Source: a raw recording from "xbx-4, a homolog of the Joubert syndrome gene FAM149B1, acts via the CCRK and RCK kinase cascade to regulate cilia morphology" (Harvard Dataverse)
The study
The authors study XBX-4, the worm homolog of the Joubert syndrome protein FAM149B1, in sensory cilia. The deposit holds GFP time-lapses of amphid, phasmid and AWA cilia in wild type and dyf-18 mutants (DYF-18 is the worm CCRK kinase), made for kymographs and particle velocities. It includes recordings the authors filed as not moving or discarded, so movement should not be assumed.

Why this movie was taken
It is one of several phasmid recordings in the dyf-18 mutant. It shows a live worm's tail, imaged at the cilia of the phasmid sensory neurons. Grey is XBX-4::GFP, expressed from the xbx-4 promoter (promoter and tag order inferred from the file name); dendrites and tissue autofluorescence can also appear. Single plane, one channel (488 nm), 512 x 512 px, 0.133 µm per pixel; 428 frames, 0.301 s apart, 0 to 128.4 s. No stimulus is recorded; age, immobilisation and body orientation are unknown. Lightly smoothed, fixed contrast with gamma 0.5 (bright spots may clip), no bleach correction. Probably motion-aligned before deposit, so shifting black edges and whole-image jumps or rotations can be artefacts.

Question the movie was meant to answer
Where is XBX-4::GFP in and around phasmid cilia of a dyf-18 mutant, and do any particles of it move along the cilia?

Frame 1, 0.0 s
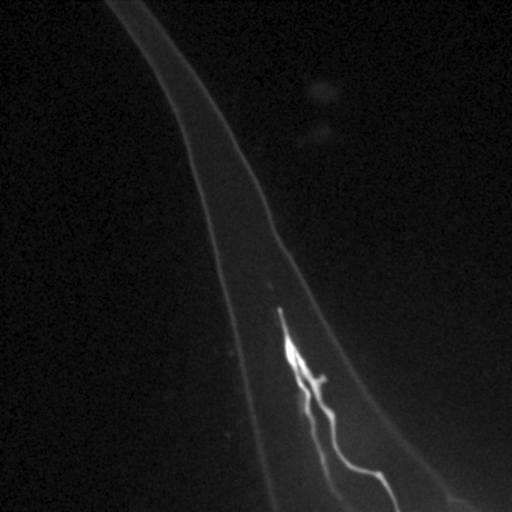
The phasmids are paired tail sense organs, each served by two ciliated neurons, PHA and PHB. Their dendrites run toward the tail tip, and each ends in a cilium reached through a sheath-and-socket channel. Intraflagellar transport (IFT) builds and maintains these cilia: kinesin-2 motors carry trains outward along microtubules and dynein returns them. In other work, DYF-18/CCRK acts upstream of the MAK-family kinase DYF-5 to limit cilium length, and losing either lengthens rod-like cilia [PMC9391949]. The recording asks where XBX-4 sits without DYF-18, and whether it travels in particles.

At the start, XBX-4::GFP fills two neighbouring dendrites, probably PHA and PHB of one side, and is most concentrated in two elongated swellings near their endings. One thin process, about 3.5 µm long, continues toward the tail tip with weaker signal, probably the distal part of a cilium. From the tip of this process to the inner end of the brighter swelling is about 8 µm, close to the length of a normal phasmid cilium [PMC11043347]. The swelling could therefore include proximal cilium as well as base, but no transition-zone marker separates the two. A very faint streak runs beside the process and ends level with its tip; it may be the partner's cilium out of focus, or unrelated background. A short spur leaves one dendrite just before its swelling, possibly an abnormal branch. The signal is largely continuous, with no distinct IFT-like particles; clipping could hide them in the swellings, and one frame cannot reveal transport.

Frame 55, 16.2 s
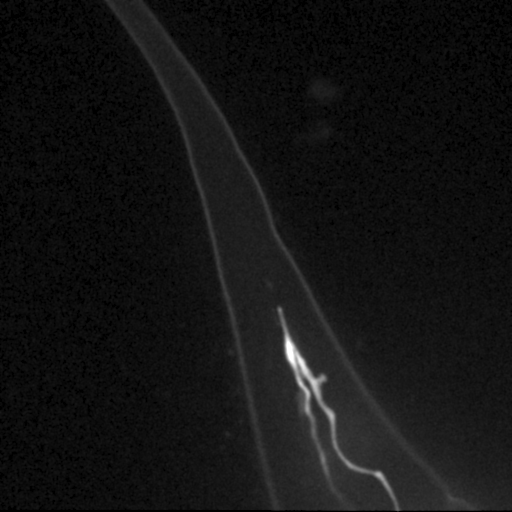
XBX-4::GFP keeps the same distribution over these 16 s: concentrated in the two swellings, continuous along both dendrites, and weaker in the thin distal process. The process does not visibly lengthen or shorten, and its end stays about one and a half times as bright as its shaft, which may be a small tip pool, a wider tip or the process tilting along the optical axis. The spur also stays in place and keeps its shape, so it behaves like a stable part of the dendrite rather than a passing vesicle.

The dendrites, spur and unclipped swelling lose about 16 to 19% of their signal together, and the process loses slightly more. With no compartment gaining, that fits photobleaching better than export of XBX-4 into the cilium.

No discrete particle can be followed along the process from frame to frame. In other work, IFT trains move at roughly 1 µm/s, so one would take a few seconds, about a dozen frames, to cross. Bright trains should therefore have shown as slanted tracks; faint ones, balanced flux or a diffusing pool could still look like this.

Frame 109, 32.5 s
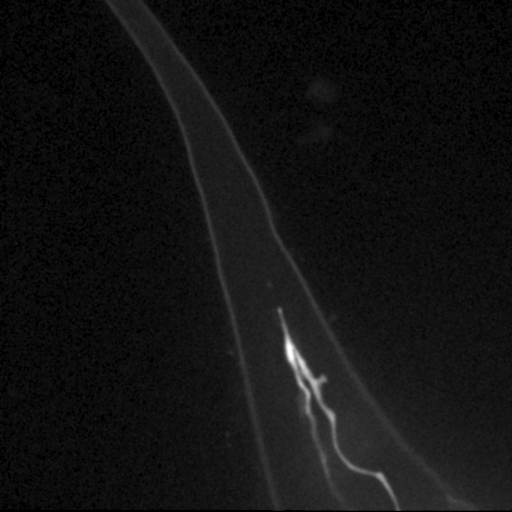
The two phasmid endings hold XBX-4::GFP in the same arrangement for another 16 s: most in the paired swellings, less in the dendrites, least in the thin distal process. The process keeps its length and its slightly brighter end, and the spur keeps its shape, so neither shows growth, retraction or budding on this timescale.

The neurons lose roughly another fifth of their signal, mostly as expected from photobleaching. The neuron with the brighter swelling does not fade evenly, however: its dendrite drops faster between about 20 and 28 s and then levels off. Bleaching alone would not do that, so this neuron probably also drifts slightly out of the focal plane.

As the clipped area shrinks, more of the swellings can be read, and the signal there is smooth rather than broken into granules. XBX-4 is probably a broad pool here, either held at the ciliary base or simply filling a wider volume; without a volume marker these cannot be separated.

No bright spot travels along the process, and only its end stands out, which weakens the case for large, bright XBX-4 particles. Faint or infrequent trains, or diffusing protein, remain possible.

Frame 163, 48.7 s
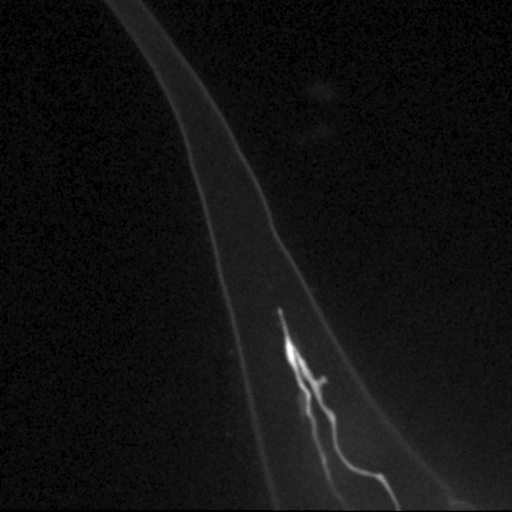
The phasmid endings keep their XBX-4::GFP pattern, but at about 37 s the neuron with the brighter swelling brightens abruptly. Within two or three frames its dendrite gains about a third, the distal process over a quarter and the swelling about 15%, while the partner's swelling hardly changes and the more distant bend of the partner's dendrite dims. No transport could refill a dendrite, swelling and process at the same instant over more than 20 µm. The worm has most likely shifted in depth, bringing one neuron closer to the focal plane. Because of this step, the process is brighter at 48.7 s than at 32.5 s, which must not be read as XBX-4 entering the cilium.

The process brightens with the brighter ending and not with its partner's swelling, which suggests, without proving it, that it is the cilium of that neuron. The refocusing also shows that focal depth contributes to the brightness difference between the two swellings, though that neuron may hold more XBX-4 as well.

Apart from the step, the neurons keep bleaching. The process neither grows nor retracts measurably, and the spur and dendritic bends hold their shape. No discrete particle can be followed along the process from frame to frame.

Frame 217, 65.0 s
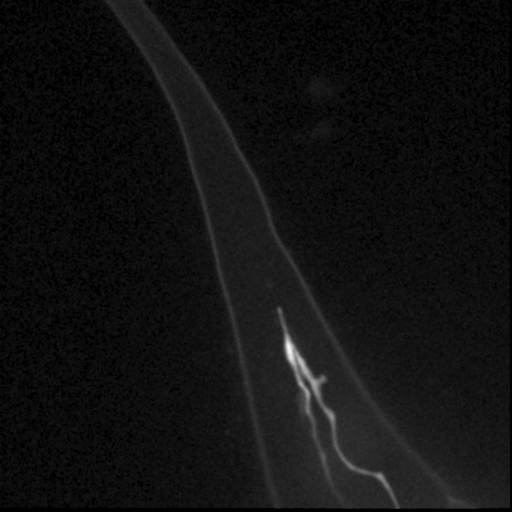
The phasmid endings keep the same XBX-4::GFP layout at 65 s: a strong pool in the swellings, continuous signal in the dendrites, and a weaker distal process. The process holds its length, and the spur and dendritic bends hold their shape, so this mutant's endings are structurally stable over about a minute.

At about 58 s the two neurons slip together by about 0.2 µm within a second. Around the same time the dendrite of the brighter neuron loses about a quarter of its signal, while the spur and a far bend of the partner's dendrite brighten by about a tenth. This rigid slip with opposite brightness changes again points to a small change in focal depth, roughly undoing the earlier one, and not to cilium movement or transfer of XBX-4.

The brighter swelling no longer clips, leaving one smooth, elongated peak just before the process begins. Over the interval as a whole neither the process nor the dendrites gain signal, which still favours bleaching over redistribution.

No distinct spot travels along the process in any stretch of this interval. That counts against a stream of bright XBX-4 particles but not against faint ones.

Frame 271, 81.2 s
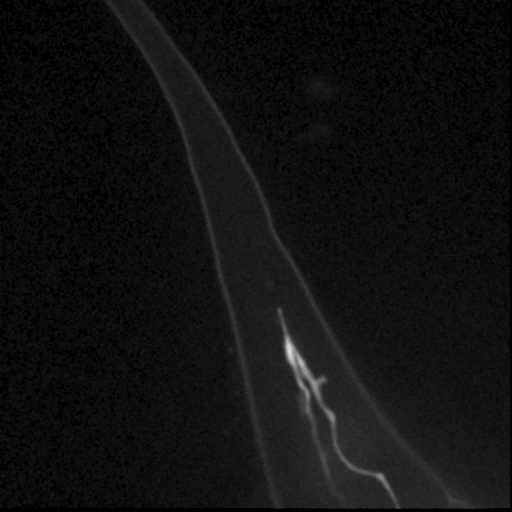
The phasmid endings still show no net movement of XBX-4::GFP at 81 s. The swellings hold most of it, the dendrites carry a continuous signal, and the distal process stays weaker and the same length. The spur keeps its forked outline, which further supports a stable side branch of the dendrite.

The brighter swelling loses about another fifth, without the process or dendrites brightening. This fading says little about XBX-4 turnover: if the whole ending is lit evenly, held and freely exchanging protein would bleach at similar rates. Bleaching one region and watching for recovery would tell them apart.

The end of the process remains about one and a half times as bright as its shaft across this interval, although it looks weaker in single frames, so the contrast flickers rather than fades. A small tip pool therefore remains possible, alongside a wider tip or a tip lying nearer focus. No distinct particle can be followed along the process, so bright transport is unlikely here and only faint transport remains open.

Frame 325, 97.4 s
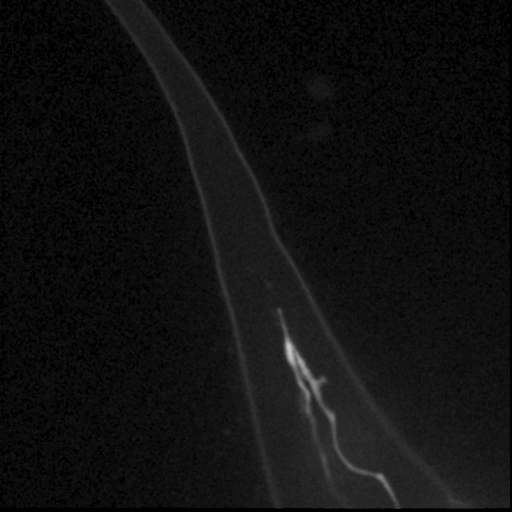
The phasmid endings still hold XBX-4::GFP in the same places at 97 s, with no net transfer between dendrite, swelling and distal process. The process keeps its length, and the spur its fork, while the swellings and dendrites lose a further 13 to 20%, as continued bleaching would predict.

The end of the process stays brighter than its shaft by the same proportion as at the start. Tip and shaft are bleaching in step, so a small standing pool at the tip is possible, but a wider tip or one nearer the focal plane would give the same steady ratio.

The very faint streak beside the process is still there and still ends level with the tip. It might be an out-of-focus part of the partner's cilium, but autofluorescence of the surrounding channel is equally plausible, so it does not settle where that cilium ends. A separate faint spot lies about 3.7 µm beyond the tip and holds its place. No particle can be followed along the process, leaving a steady or finely exchanging XBX-4 pool as the simplest description.

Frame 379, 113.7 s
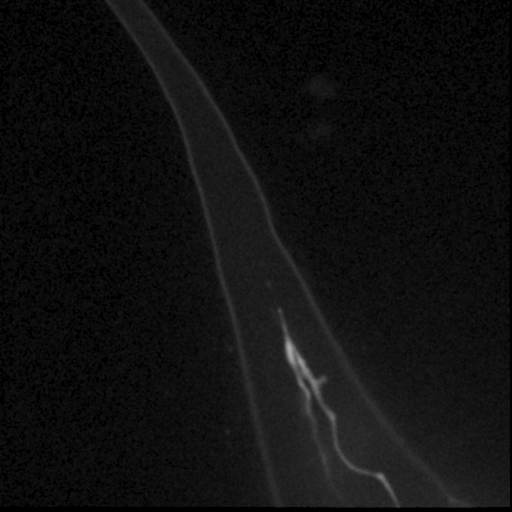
The phasmid endings keep XBX-4::GFP in the same compartments at almost 114 s. The pool in the brighter swelling loses more than a quarter of its remaining signal, and its own dendrite loses as much, so continued bleaching, perhaps with a little defocus, remains the simplest reading. The distal process holds its length, and the spur stays forked, so this mutant's endings remain structurally stable.

The process still ends in a bright point, about one and a half times its shaft. That keeps a small tip pool possible, though a wider tip or a tilt in focus would give the same contrast.

The compact spot about 3.7 µm beyond the tip stays exactly where it was, so it is not a particle travelling outward. It stands out more only because everything else is bleaching; its own signal barely changes. That steadiness fits an autofluorescent granule better than XBX-4::GFP in the partner's cilium, but drifting into focus could also offset bleaching, and this channel cannot tell them apart. Within the process, no particle can be followed.

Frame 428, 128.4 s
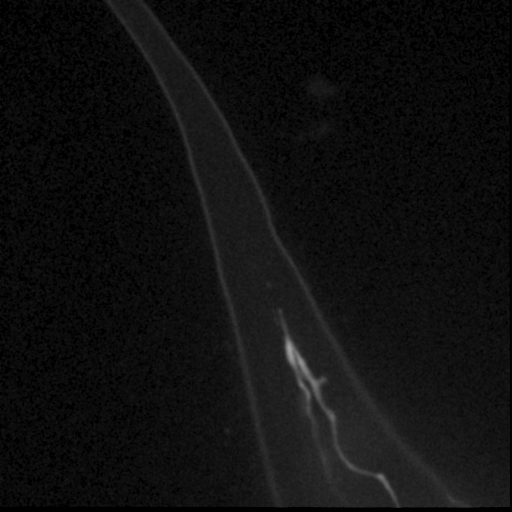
The phasmid endings finish the 128 s recording with XBX-4::GFP where it began: most in the swellings, continuous in the dendrites and weaker in the distal process. The process keeps its length and the spur its fork, so the dyf-18 mutant's endings neither grow nor retract measurably.

The dendrites and spur now hold only about a fifth of their starting signal and the process slightly less, with no compartment gaining. The end of the process looks weak in the last frame, but averaged over this interval it is still about one and a half times as bright as the shaft, so the tip contrast has lasted throughout. Whether that is a true XBX-4 pool or a wider tip is not established. The spot beyond the tip stays in place at nearly constant brightness, so it gives no evidence of XBX-4 being released outward. The faint streak flanking the process also persists and could be part of the partner's cilium, but it is too weak to identify.

No trackable particle crosses the process in this interval, so XBX-4 is probably a broad pool, either retained or exchanging finely. Faint IFT-linked movement is still possible, and one mutant animal cannot tell which features come from losing DYF-18.

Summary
Phasmid neurons probe the outside world through cilia at their dendrite endings, which IFT motors build and maintain. In this dyf-18 mutant, two neighbouring neurons, probably PHA and PHB of one side, carry XBX-4::GFP along their dendrites from 0 s. They concentrate it in paired swellings that may be ciliary bases or engorged proximal cilia. One thin distal process, about 3.5 µm long and probably ciliary, carries about a tenth of the brighter swelling's signal.

This layout persists to 128.4 s. The process neither grows nor retracts measurably, and the side spur and dendritic bends keep their form. The dendrites, spur and process fall to about a fifth of their starting signal, so bleaching explains the loss better than transfer between compartments. Two abrupt changes interrupt this decay. At about 37 s one neuron's dendrite, swelling and process brighten together while a far bend of its partner dims, and at about 58 s the change largely reverses as both neurons slip by about 0.2 µm. Both are best read as shifts in focal depth. The process tip stays about one and a half times as bright as its shaft, a possible small pool. XBX-4 thus behaves as a stable overall distribution, though individual molecules may be held, diffusing or exchanging in balance.

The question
The movie answers the question partly. Its location is fairly clear throughout: XBX-4::GFP fills both dendrites, is strongest in the swellings and weaker in the distal process. The later, unclipped frames show the swellings best. Without a transition-zone or volume marker, base and cilium cannot be separated, nor true enrichment from greater thickness.

For movement, following the process through all 428 frames shows no track crossing it and no net outward motion. Moving patches of about 10 to 15% of the local signal would have been seen. In one wild-type recording from the same set, faint XBX-4 streaks do run toward the tip of one cilium, at about 0.7 µm/s. Those differ from the local signal by only a few percent, and streaks that faint would be missed in this dimmer, noisier mutant process. Bright XBX-4 trains are therefore unlikely here, but weak transport is neither shown nor excluded. In the outermost 2 µm, brightness changes at the tip slightly precede those nearer the base, which could be inward movement or focus wobble. More animals of both genotypes, with a brighter or less bleached signal, are needed to judge any effect of dyf-18.

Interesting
1. One dendrite bears a forked spur just before its swelling from 0 to 128.4 s. It could be an abnormal branch or a membrane protrusion left by faulty ending development. A short side branch also appears on a dendrite in one wild-type recording, so branching alone need not be a mutant effect. Scoring a membrane marker in many wild-type and dyf-18 tails would test whether it recurs near the cilium.

2. A faint spot lies about 3.7 µm beyond the process tip, roughly in line with it, and never moves. It weakens until about 37 s and then stays level or rises slightly while the neurons bleach. A granule of autofluorescence is the likelier reading, though part of a longer cilium carrying little XBX-4 is possible. A faint streak also flanks the process throughout, and a similar one lies beside a wild-type cilium, so it is probably not specific to the mutant. A z-stack with a ciliary membrane or tubulin marker, plus an untagged control, would separate these.

3. The spur-bearing dendrite is locally thick at a bend, and this thickening stays put throughout. It could be a varicosity, stalled cargo or simply a fold. Another dyf-18 recording shows similar bead-like thickenings along its dendrites. Their cause is a guess. A cytosolic fill, microtubule and vesicle markers, and z-stacks would distinguish these.

